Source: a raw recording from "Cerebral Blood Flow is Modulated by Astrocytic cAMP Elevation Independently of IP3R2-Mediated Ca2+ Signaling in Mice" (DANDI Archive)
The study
The authors ask whether a rise in cAMP in mouse cortical astrocytes changes blood vessel diameter, and whether that needs calcium release through IP3R2. bPAC, a bacterial enzyme that makes cAMP under blue light, was expressed in astrocytes by AAV.

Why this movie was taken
It is one of many recordings in the collection, which also includes control mice and IP3R2 knockouts; nobody chose it for what it shows, and it may be uneventful. Awake male C57BL/6j bPAC mouse, about 10 weeks; somatosensory cortex from above, one-photon macroscope. Left: fluorescence of a red astrocyte calcium indicator (brighter when calcium rises); vessels are dark and single cells are not resolved. Right: smoothed change from the first 14 s (mid-grey none, white brighter, black dimmer; -68.5% to +68.5%). Blue light 14.2 to 15.2 s; an even flash then is light leaking into the camera. The clip is an excerpt, 0 to 89.4 s, 150 frames 0.6 s apart, each averaging 3 raw frames. Fixed contrast, gamma 0.7. Motion and bleaching are not corrected; these and blood volume also change brightness. Scale not recorded; the view may be rotated or mirrored.

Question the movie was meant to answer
Does astrocyte calcium fluorescence change after the blue-light pulse in a bPAC mouse, and if so when and where?

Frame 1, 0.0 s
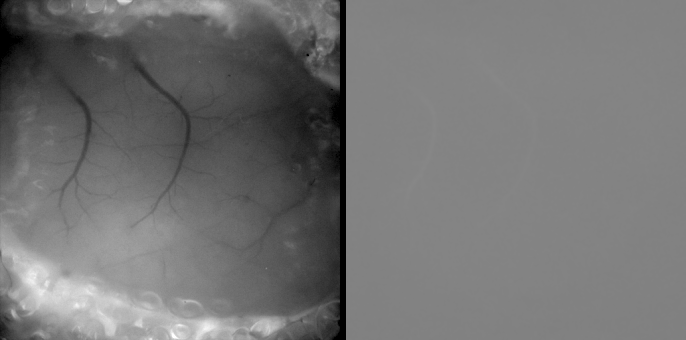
The cortex under this window is a mesh of astrocytes whose endfeet wrap the vessels that plunge from the pial surface. These astrocytes carry a calcium indicator and bPAC, which makes cAMP from ATP under blue light. Astrocyte calcium classically rises when Gq-coupled receptors, for example those for noradrenaline, generate IP3 and open IP3R2 on the endoplasmic reticulum. cAMP is a separate messenger acting through PKA and Epac, so the pulse at 14.2 s asks whether cAMP alone can engage calcium, and whether vessels follow.

For now the astrocytes are at rest. Their pooled fluorescence forms a diffuse haze, brighter toward one side of the window, which could reflect viral expression or uneven illumination as much as resting calcium. Two large surface vessels and their fine branches stand out dark because haemoglobin absorbs light and blood lacks indicator; their tapering trees could be veins or arteries, which this frame cannot settle.

The change map is almost uniformly neutral, so no patch of astrocytes is departing from baseline. Only the two trunks are faintly brighter than their 14-s average, probably because they hold slightly less blood or are slightly narrower at this instant, or the brain has shifted a little, rather than because of calcium.

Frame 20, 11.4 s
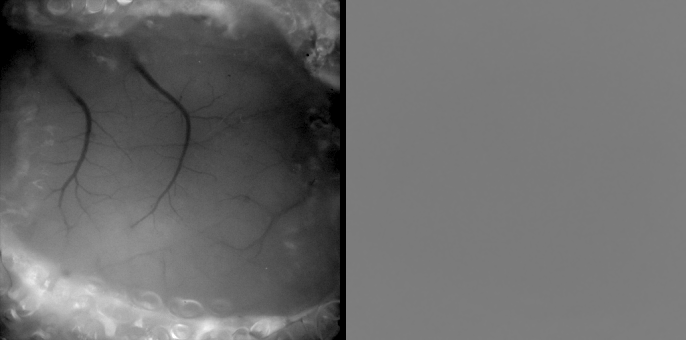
The astrocytes have not been stimulated yet, but their pooled signal already makes one small, slow bump. Fluorescence starts about 2% above its 14-s average, climbs to about 5% by 2.4 s, passes below average near 5.4 s and settles 2 to 3% below it. The swing is about 8%. It is largest in the exposed cortex, 6% around the trunks, and two to three times smaller at the margins, with no travelling front.

Bleaching alone should give a smooth decline, so this rise and fall needs something else. In awake mice, arousal and movement release noradrenaline, which drives widespread astrocyte calcium rises, and a small event of that kind could look like this. A slight increase in blood volume would also absorb more light, and the trunks do become about 5% deeper against the tissue at 5.4 to 6.0 s, with no change in width. The frames cannot separate these.

By 11.4 s the signal is flat just below its average. Any cAMP-driven response must stand clearly above a spontaneous swing of this size and shape.

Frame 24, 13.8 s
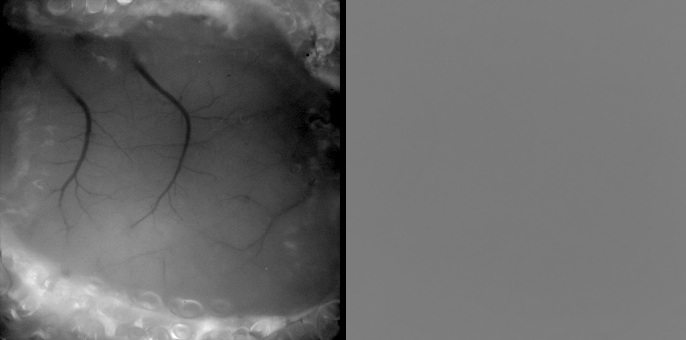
The astrocytes stay at rest through the last frames before the pulse. Their pooled calcium signal holds just below its 14-s average from 11.4 to 13.8 s, with no focus, front or spreading patch in the change map, and the two trunks and their branches keep the same width and darkness.

The earlier fall has therefore neither deepened noticeably nor reversed. Progressive bleaching would be expected to keep pulling the signal down, so over these seconds it is too slow to see, but the plateau does not tell us whether the preceding bump came from calcium, blood volume or illumination.

This steadiness gives a clean reference. bPAC has low activity in the dark, although its expression can raise resting cAMP in some cells (PMC8522238), so cAMP here is probably low but may already sit somewhat above that of ordinary astrocytes; the movie does not report it. The light arrives 0.4 s from now, and what matters is the signal that remains once the leak flash ends at 15.2 s.

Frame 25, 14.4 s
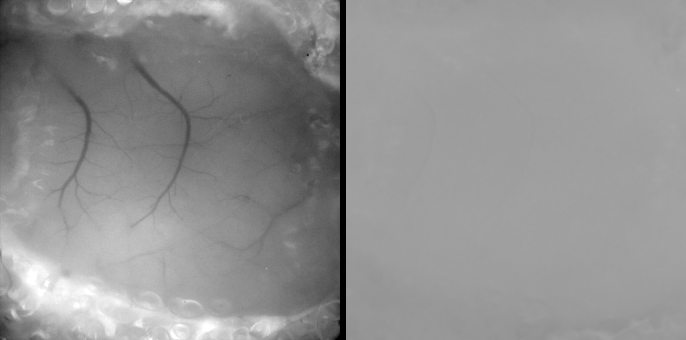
The blue light is now on, so bPAC in the astrocytes should be converting ATP to cAMP, although nothing here reports cAMP. In other work the enzyme switches on well within a second and stays active for several seconds to tens of seconds after the light ends, so cAMP probably builds up beyond this 1-s pulse.

The brightening is not evidence of astrocyte calcium. It appears in one 0.6-s step and is nearly even across the window, lifting the dark margins and vessel trunks along with the tissue, as leaked light would. A calcium rise should instead follow the indicator-expressing tissue and take time to develop. The faint trunk outlines in the change map probably come from blood absorbing some of the added light or a slight shift, since the trunks keep their width and course.

Any early calcium change would be hidden under this flash, so the response remains unread until after 15.2 s.

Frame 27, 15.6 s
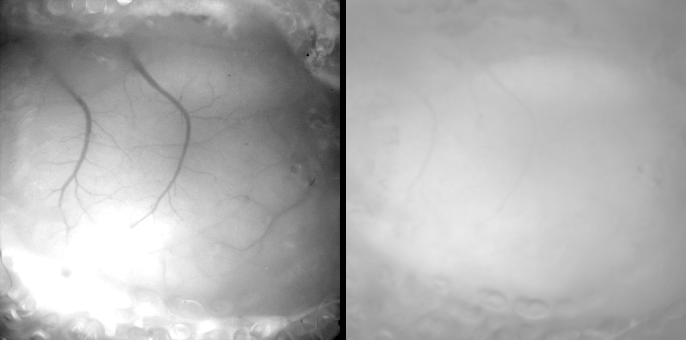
The astrocytes have probably begun a large, near-synchronous calcium rise. Pooled indicator fluorescence averages about 36% above baseline across the window at 15.6 s and about 50% in the strongest tissue, after the blue light has ended, far above the roughly 17% flash and the earlier drift. The rise is strongest in the lower central tissue and in a broad patch beyond the top of the second trunk, and weakest at the margins. That unevenness is already faintly visible at 15.0 s, so the response was not entirely hidden by the flash, as I had expected.

The near-simultaneous brightening, without a travelling front, suggests many cells being driven together. cAMP could act through PKA, which potentiates calcium release through IP3R2 (PMC5471599), or through Epac and phospholipase C making IP3; the movie cannot tell. Light-evoked arousal is an alternative. Blue light also directly brightens some red indicators, but in R-GECO1 that effect halves within about a second (PMC3586699), which fits a rise steepest after light-off less well.

The trunks brighten less than tissue and show no clear width change, so calcium appears to lead any vascular response.

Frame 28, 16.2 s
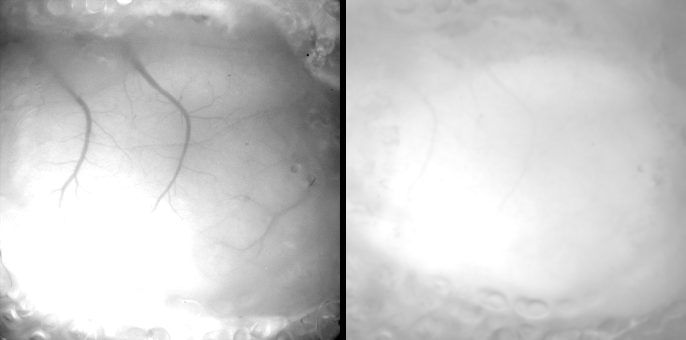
The astrocytes are still raising calcium a full second after the light ended, so the rise now outlasts its trigger. The change map climbs across the whole tissue window and reaches its +68.5% ceiling around the lower ends of the two trunks, so the true peak there is hidden. The region near the second trunk that lagged at 15.6 s has largely caught up, while the margins stay lower.

Leaked light cannot do this, and direct brightening of the indicator by blue light should have stopped growing at light-off. The continued rise fits bPAC still making cAMP, probably with store release feeding back on itself, although arousal is not excluded. The widening bright area is probably neighbouring tissue crossing the display limit, not a calcium wave. Its uneven strength may reflect bPAC expression or light dose.

The fine vessel ends vanish into this glare, not by constricting; the visible trunks keep their width.

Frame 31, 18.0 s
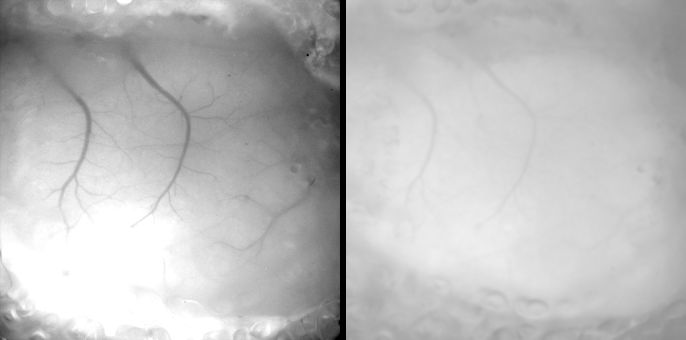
The astrocytes pass their calcium peak and begin clearing it. Pooled fluorescence climbs until about 16.8 s, averaging at least 56% above baseline, when the area at the +68.5% ceiling is largest, so its true maximum stays hidden. It then falls by 17.4 s and again by 18.0 s, yet remains about 43% up. Tissue across the window dims together, so the shrinking bright area is a shared decline, not a retreating wave.

bPAC is probably still active, so calcium may be falling while cAMP stays high. SERCA reuptake, plasma-membrane extrusion and IP3-receptor inactivation could all contribute, but this movie cannot separate them.

The trunks keep deepening against the tissue as calcium falls: their contrast is about a quarter above baseline at 18.0 s, 1.2 s after the tissue peak, and higher than at equal brightness on the way up. More absorbing blood would do this and would exaggerate the calcium decline, as could a small focus change. Their width does not change measurably. A control mouse in the same collection shows a smaller deepening after its flash, and blue light alone can dilate arterioles (PMC5290324), so this cannot be credited to astrocyte cAMP.

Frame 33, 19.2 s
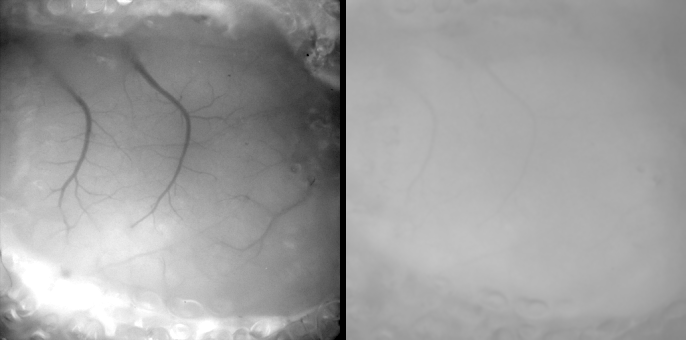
The astrocytes are clearing calcium quickly and together: the pooled signal nearly halves in 1.2 s, from about 43% above baseline averaged over the window to about 25%. The two 0.6-s steps are similar in size, so the fall is not yet levelling off. The tissue near the lower vessel ends stays slightly brighter than the rest, falling from about 54% to 33%, but no front moves across the window.

bPAC is known to outlast its light by many seconds, so cAMP is probably still raised. If so, calcium is not simply tracking cAMP, and reuptake and extrusion are outpacing release, perhaps because IP3 receptors have inactivated or stores have partly emptied. A brief arousal response to the light could also end like this.

The trunks persist in the change map only as thin, fainter lines; their extra depth against the tissue has fallen from about a quarter to about 14%. Any added blood or focus change behind it is therefore reversing together with the calcium signal, and the trunks show no clear width change. Increased blood volume in the tissue could still steepen the fall.

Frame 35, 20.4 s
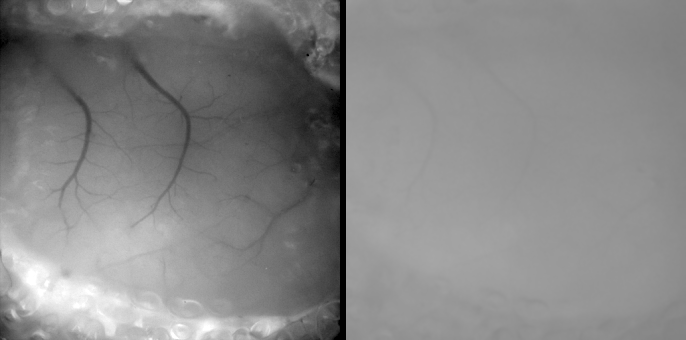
The astrocytes keep clearing calcium and are now nearing baseline: their pooled signal falls from about 25% to roughly 12% above it. It has again about halved in 1.2 s, as it did over the previous interval, so the fall is slowing in absolute terms. A decline close to proportional to what remains is what reuptake and extrusion would give once release has largely stopped, although the indicator's own unbinding rate also shapes it.

The tissue dims almost evenly, with only a slight excess left below the vessel ends, where the response was strongest. That suggests each region is recovering locally rather than a wave withdrawing. In neurons a cAMP-gated current driven by a brief bPAC flash takes about 10 s to halve (PMC8522238). If astrocytes are similar, cAMP is still raised 5 s after the light and is no longer holding calcium near its peak.

Both trunks keep their width, and their outlines in the change map continue to fade, so no dilation is evident. Growing blood volume in unresolved vessels could still deepen the decline.

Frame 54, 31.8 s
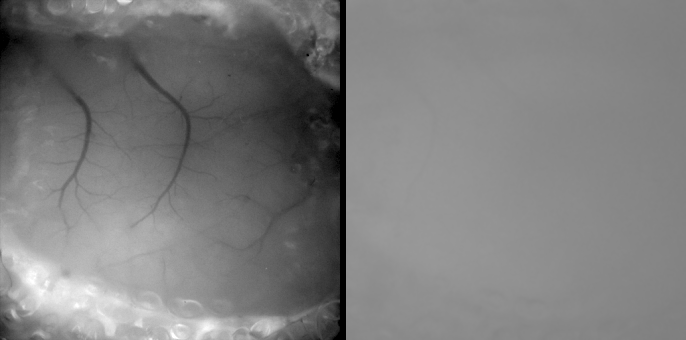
The astrocytes stop clearing calcium short of baseline. Their pooled signal drops from about 12% to 7% by 22.2 s, then turns upward instead of decaying: it creeps to about 9% by 25 s, holds there, makes a brief bump to about 12% at 30.6 s and is back at 7% by 31.8 s. Had it kept halving every 1.2 s, it would have been near zero by about 26 s.

A plateau that rises cannot be slow indicator recovery alone. Weak release driven by lingering cAMP or renewed arousal could hold it, although its average level is little larger than the pre-pulse drift, and slow changes in blood volume or illumination could add to it. The 30.6 s bump rises and falls within about 2 s, which suits a passing arousal or movement episode.

The residue is uneven: tissue around the first trunk sits at about 10 to 15%, peaking near 18% at 30.6 s, while tissue beyond the second trunk and around the third, branching vessel is nearer baseline. Local calcium handling could differ, or extra blood could be absorbing light there. The resolved vessels show no convincing width change, so dilation remains unproven.

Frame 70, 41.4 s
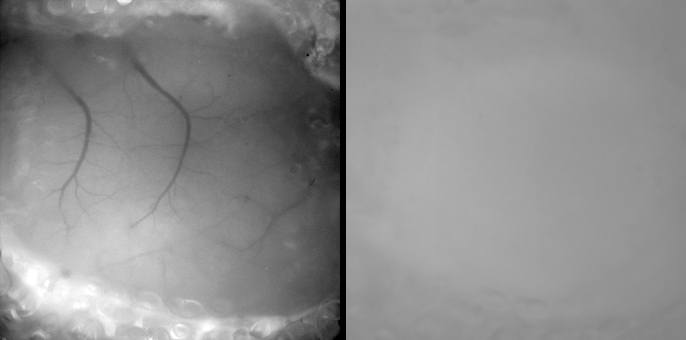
The astrocytes are probably raising calcium again, about 26 s after the light ended. Their pooled signal climbs back to about 11% above baseline at 33.6 to 34.2 s, sinks to about 5% at 39.6 s, then jumps to about 16% by 41.4 s. The plateau left by the first response is therefore a fluctuating signal that nearly returns to rest.

The new rise is far smaller than the first. It is broad, strongest around the first trunk, where it reaches about 23%, and weaker at the window's margins, so it follows the tissue more than an even illumination change would. No front is resolved.

With no new blue light, a spontaneous arousal or movement event releasing noradrenaline is a good candidate, and a control mouse in the same collection shows broad rises of similar size at times unrelated to the light. Renewed store release in cells still primed by cAMP is therefore possible but not needed. Less blood absorbing light could also contribute: the trunks are slightly less deep against the tissue during the jump, but they show no convincing width change.

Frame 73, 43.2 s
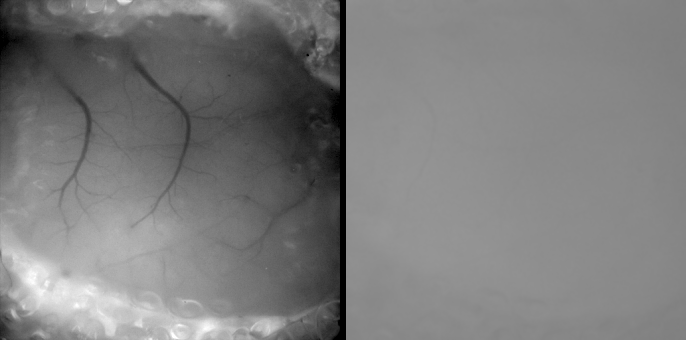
The astrocytes' second rise is already over: their pooled signal stays near 15-20% above baseline at 42.0 s, then falls across the whole window to about 10% at 42.6 s and 5-10% at 43.2 s. From its jump to this point, the event lasts only a few seconds. Tissue dims together, without a withdrawing front, and the excess around the first trunk shrinks with it.

Calcium clearance could produce this fall, which is about as fast as the recovery from the light-evoked peak. A brief arousal or movement episode still fits well. The fine vessels also look sharper as the signal drops, so a small focus change from brain movement may have contributed; I should therefore hold the calcium reading of this bump more loosely than before.

The first trunk reappears as a faint dark line in the change map. Slightly more blood in it or a small displacement could explain this, but its width does not clearly change, so dilation remains unproven.

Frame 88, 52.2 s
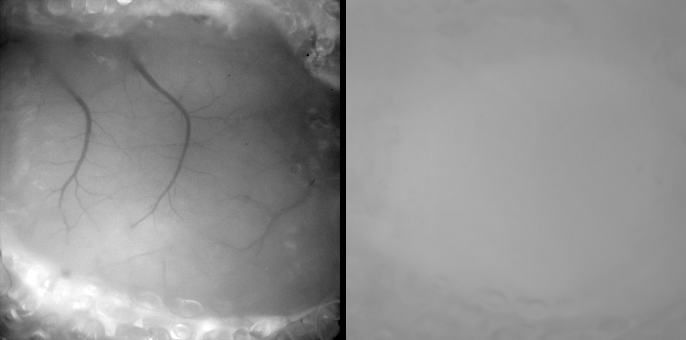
The astrocytes are most likely entering another calcium rise, about 37 s after the light ended and about as large as the one near 41 s. Their pooled signal first drifts between about 3 and 8% above baseline from 44.4 to 49.8 s, starts to lift at 50.4 s, most clearly around the first trunk, and reaches about 24% there and 17% over the window by 52.2 s. The rise fills the exposed cortex while the surrounding margins respond less, which illumination drift would not explain. No front is resolved.

This return from near rest argues against a continuously sustained release by cAMP. Repeated arousal or movement with noradrenaline release fits well; intermittent release from refilled stores, perhaps sensitised by lingering cAMP, is also possible. The 14-s baseline is too short to say whether the pulse made such events more frequent.

As the rise begins, at 51.0 s, the brain shifts very slightly sideways and the trunks show as faint bright lines in the change map. That supports a movement episode at the onset. The trunks then nearly vanish from the map and their width changes by no more than about 5%, so no vascular response is resolved, though less blood or a slight focus change could add to the brightening.

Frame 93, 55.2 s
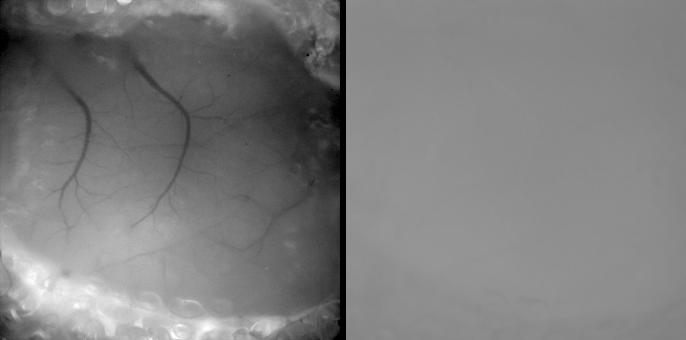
The astrocytes end this third clear rise within a few seconds. Their pooled signal peaks at 52.8 s, about 18% above baseline over the window and 25% around the first trunk, eases slightly through 54.0 s, then falls to about 12% at 54.6 s and 7% at 55.2 s. The whole tissue dims with no withdrawing front, although tissue around the third, branching vessel peaks and falls a few tenths of a second later than tissue around the first trunk. A few seconds of calcium release followed by rapid reuptake and extrusion would look like this, and a passing arousal or movement episode remains a good candidate for the trigger.

The margins rise and fall with the cortex at a little over half its amplitude, the same proportion as in the light-evoked response. Light scattered out of the brightening cortex would do this, so their dimming does not by itself argue against calcium.

The trunks and fine vessels are deepest against the tissue at 53.4 s, just after the peak, and less so by 55.2 s, with little change in width. A brief increase in absorbing blood or a small focus change could have started the drop, yet no dilation is resolved.

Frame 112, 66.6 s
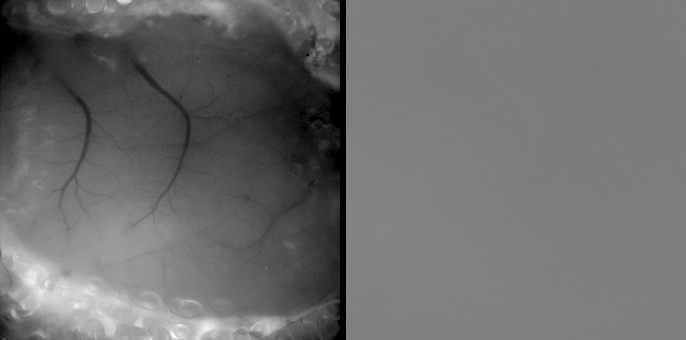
The astrocytes return to rest, pass through a weaker fourth rise, and return again. Their pooled signal is within a few percent of baseline from 56.4 to 60.6 s, lifts by 61.2 s, and peaks near 63.6 s at about 8% over the window and 13% around the first trunk. It then eases and is back at baseline by 66.0 to 66.6 s. The margins respond less and no front is resolved, so this looks like a broad, shared fluctuation of the tissue.

The three clearest late rises peak near 41, 53 and 64 s, about 11 s apart, but the smaller bumps before them, near 31 and 34 s, do not fit that spacing, so a true rhythm is doubtful. Recurring arousal with noradrenaline release still fits, as do cycles of store release and refilling. Arterial walls in awake mice also oscillate near 0.1 Hz (PMC12361817), and changes in absorbing blood could contribute. The trunks are less deep against the tissue as this rise begins and at 66.6 s, which suggests slightly less blood in them or a small shift; their width does not clearly change.

Full recovery argues against lasting calcium elevation or much bleaching.

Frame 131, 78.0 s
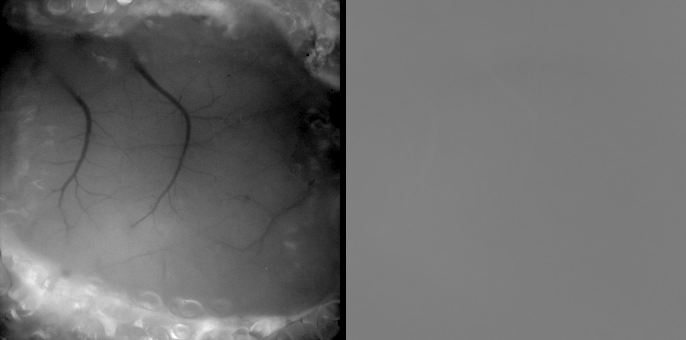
The astrocytes stay essentially at rest, about a minute after the light, with pooled calcium signal within a few percent of its pre-pulse average. The tissue around and below the first trunk lifts by 2 to 3% at 71 to 75 s, while tissue beyond the second trunk stays slightly below baseline, and the lift has eased by 78.0 s. It is no larger than the pre-pulse drift, so I do not count it as a fifth event. More than 14 s have now passed since the last clear rise, longer than the earlier spacing, which is further evidence against a regular rhythm. Waning arousal or declining cAMP could explain the pause, and the movie cannot choose between them.

Both trunks appear as faint bright lines in the change map, at 68.4 s and again at 78.0 s. Slightly less absorbing blood, perhaps from mild narrowing, is possible, but similar outlines appeared before the pulse, and a small brain shift or focus change would also produce them. Their width does not visibly change, so no lasting dilation or constriction is resolved.

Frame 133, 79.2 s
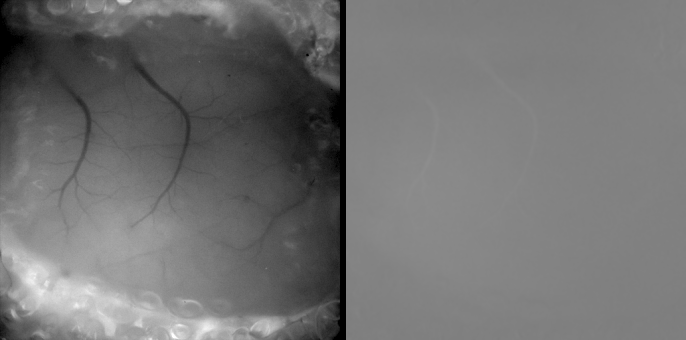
The astrocytes leave rest at 79.2 s: their pooled signal is unchanged through 78.6 s, then lifts by about 3% in a single 0.6-s step. The lift is not even. It is about 4% around and below the first trunk and only 1 to 2% at the margins, the same distribution as the earlier rises, so it may be the start of another calcium event, although it is still no larger than the pre-pulse drift.

The two trunks change at the same moment. Their outlines in the change map become clearer than at 78.0 s, so the vessels brighten proportionally more than the tissue around them. Calcium in astrocytes would not favour vessel interiors. The brain shifts slightly sideways at this frame, and a faint line appears at the window's edge, so movement is the most direct explanation. A focus change or slightly less absorbing blood could add to it. The trunks keep their width and course, so constriction is not shown. A movement episode would also fit an arousal-driven calcium rise beginning now.

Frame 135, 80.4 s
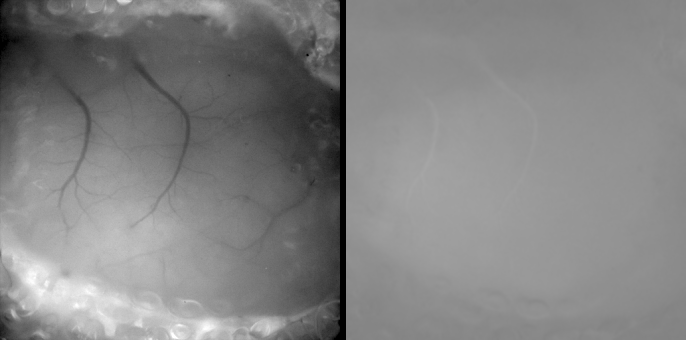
The astrocytes are most likely in another calcium rise, about 65 s after the light ended. Pooled signal climbs in two similar 0.6-s steps to about 11% above baseline, 16% around the first trunk, first around and below that trunk, then across most exposed cortex. The upper margin barely responds and the lower margin only weakly, as in the earlier bumps, and no travelling front is resolved.

So long after the pulse, a fresh arousal or movement episode releasing noradrenaline seems more likely than lingering cAMP. The brain stays displaced slightly sideways from 79.2 to 80.4 s, the largest shift of the recording so far, with faint ripples along the lower window edge. That favours movement, which could accompany arousal but also alter brightness directly.

The trunks still brighten proportionally more than tissue, by about 10% in contrast. The displacement probably accounts for much of this; less absorbing blood could contribute, but their width does not clearly change, so constriction remains unproven.

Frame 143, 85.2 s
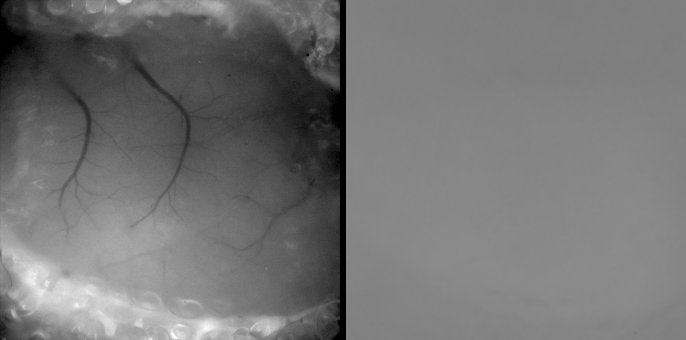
The astrocytes finish this late calcium rise and return almost to rest. Their pooled signal peaks at 81.0 to 81.6 s, about 12% above baseline over the window and 17% around the first trunk. It then eases through about 8% at 83.4 s to 3% at 85.2 s. The tissue does not dim evenly: around the first trunk it falls from 81.0 s, while tissue around the third, branching vessel peaks about half a second later and is the brighter region by 84.0 s. No sharp front is resolved, but this is a regional delay, which staggered calcium recovery or uneven blood return could produce. The decline takes about 4 s, more gradual than the abrupt falls near 43 and 55 s, so release probably tapered while reuptake and extrusion continued. A waning arousal or movement episode would fit.

The trunks' bright outlines in the change map fade at 81.0 s, while the tissue is still brightening, as the brain moves back toward its usual position. They return faintly at 83.4 s and are nearly gone by 85.2 s. A small, reversible brain displacement therefore explains the outlines better than light scattered from the calcium signal, which was greatest at the peak. The trunks show no clear width change, so neither constriction nor dilation is resolved.

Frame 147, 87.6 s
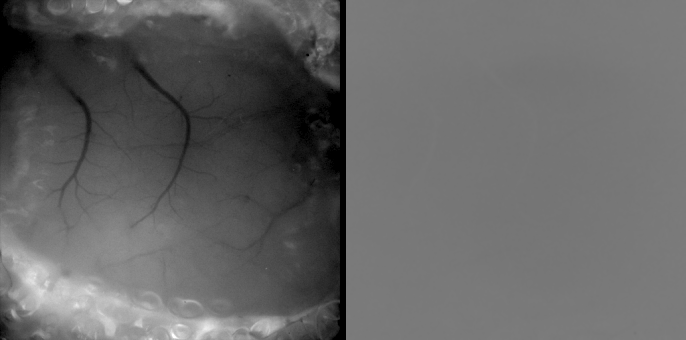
The astrocytes complete their return to rest, and their pooled signal slips under its pre-pulse average. It drops about 5% in a single step, from 3% above at 85.2 s to 2% below at 85.8 s, then drifts to nearly 5% below by 87.6 s. The fall has no focus or front and includes the margins, though they move less. Its total size matches the pre-pulse drift, but the level is lower than at any time before the pulse. It may therefore reflect more absorbing blood, slow bleaching or illumination rather than calcium below its resting level.

The trunks deepen briefly at 85.8 s, as the signal drops, then their faint bright outlines return, clearest at 87.0 s and weaker at 87.6 s although the tissue is then dimmer. Their contrast therefore does not simply follow tissue brightness; slightly less blood in them or a small focus change remains possible. Their width does not visibly change.

The large rise just after the light remains the clearest event, with no lasting calcium elevation evident by now; the smaller late bumps cannot be tied to the pulse from this recording alone.

